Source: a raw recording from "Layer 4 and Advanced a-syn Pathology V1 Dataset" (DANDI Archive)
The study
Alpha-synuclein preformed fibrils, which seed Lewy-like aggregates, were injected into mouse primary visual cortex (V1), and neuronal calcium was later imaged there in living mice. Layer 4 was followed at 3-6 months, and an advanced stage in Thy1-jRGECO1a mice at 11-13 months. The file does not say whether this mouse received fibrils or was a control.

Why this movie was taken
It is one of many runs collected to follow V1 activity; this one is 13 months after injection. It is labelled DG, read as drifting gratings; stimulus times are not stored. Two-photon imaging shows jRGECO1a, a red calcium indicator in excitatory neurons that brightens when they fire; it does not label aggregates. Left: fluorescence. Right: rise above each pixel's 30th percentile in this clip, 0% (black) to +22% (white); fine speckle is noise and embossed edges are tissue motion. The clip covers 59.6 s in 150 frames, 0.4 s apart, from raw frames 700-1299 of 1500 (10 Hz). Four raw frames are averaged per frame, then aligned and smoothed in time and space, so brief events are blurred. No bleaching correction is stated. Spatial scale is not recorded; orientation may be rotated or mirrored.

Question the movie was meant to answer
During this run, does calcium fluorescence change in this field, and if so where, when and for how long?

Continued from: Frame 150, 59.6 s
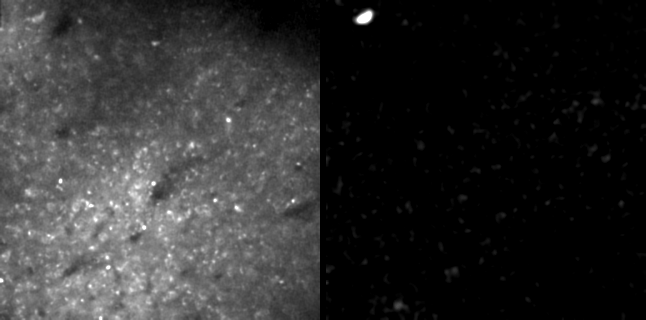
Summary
Excitatory neurons in this V1 field carry jRGECO1a, which brightens when spiking lets calcium in and fades as calcium is cleared; in Thy1-jRGECO1a mice the signal halves in about 110-180 ms (PMC6181368). Most of the population stayed near resting calcium for the whole minute. One compact site was about 20-25% raised from the start, declined almost steadily from about 7 s despite brain movement, and merged with its surroundings between 28 and 35 s. A brief event at 2.4 s, which frame blending spreads over 2.0-2.8 s, raised a site at the field's margin and neuropil in both flanks, with almost no tissue shift. Weak field-wide lifts recurred about every 4 s, with smaller ones midway, and did not track movement. The field dimmed by about 7% overall, probably through bleaching or falling excitation, since the puncta stayed sharp. From 50.0 s an element beside the vessel in the far corner switched on, climbed to about 80% and was still at 66% at the end.

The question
Largely answered. Calcium fluorescence does change, but local responses are sparse. The clearest is the corner element: at baseline until 49.6 s, rising from 50.0 s, near 80% from about 52 to 55 s, lasting over 9 s with no recorded end. The first site lasted from before 0 s to about 30 s. The 2.4 s event is real and lasted about 0.4 s or less. Field-wide lifts of 1-2% crest at about 2.4, 6.4, 10.4, 14.4, 18.4 and 22.4 s and continue, weaker, to 58.4 s. Their even timing suggests the stimulus cycle, but without stimulus times this is an inference, and stray display light cannot be excluded. Nothing here shows grating tuning or any effect of synuclein.

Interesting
1. Two sites stayed raised far longer than one burst's decay. This could mean sustained firing or impaired calcium clearance, perhaps in stressed cells. Both long signals are well supported: no other punctum changed like the first site, and focus held. The cause is a guess. Longer recordings with electrophysiology could test it, followed by phospho-synuclein staining of the same cells.

2. A weak rise of up to about 8% appears beside the first site's old position from 57.6 s. Its centre is offset by about one site's radius, so a neighbouring process is as likely as a return of the same cell. Confidence is moderate for the rise, low for its identity; the remaining raw frames would help.

3. The 4 s rhythm is also present in five other runs with the same label, including this mouse a month earlier, when it was larger and scaled with tissue brightness, as a neuropil response would. Here its 4 s component is about equal in dim and bright tissue, which also fits stray light or out-of-plane glow. Stimulus timestamps and a run with the laser off but the display on would separate them.

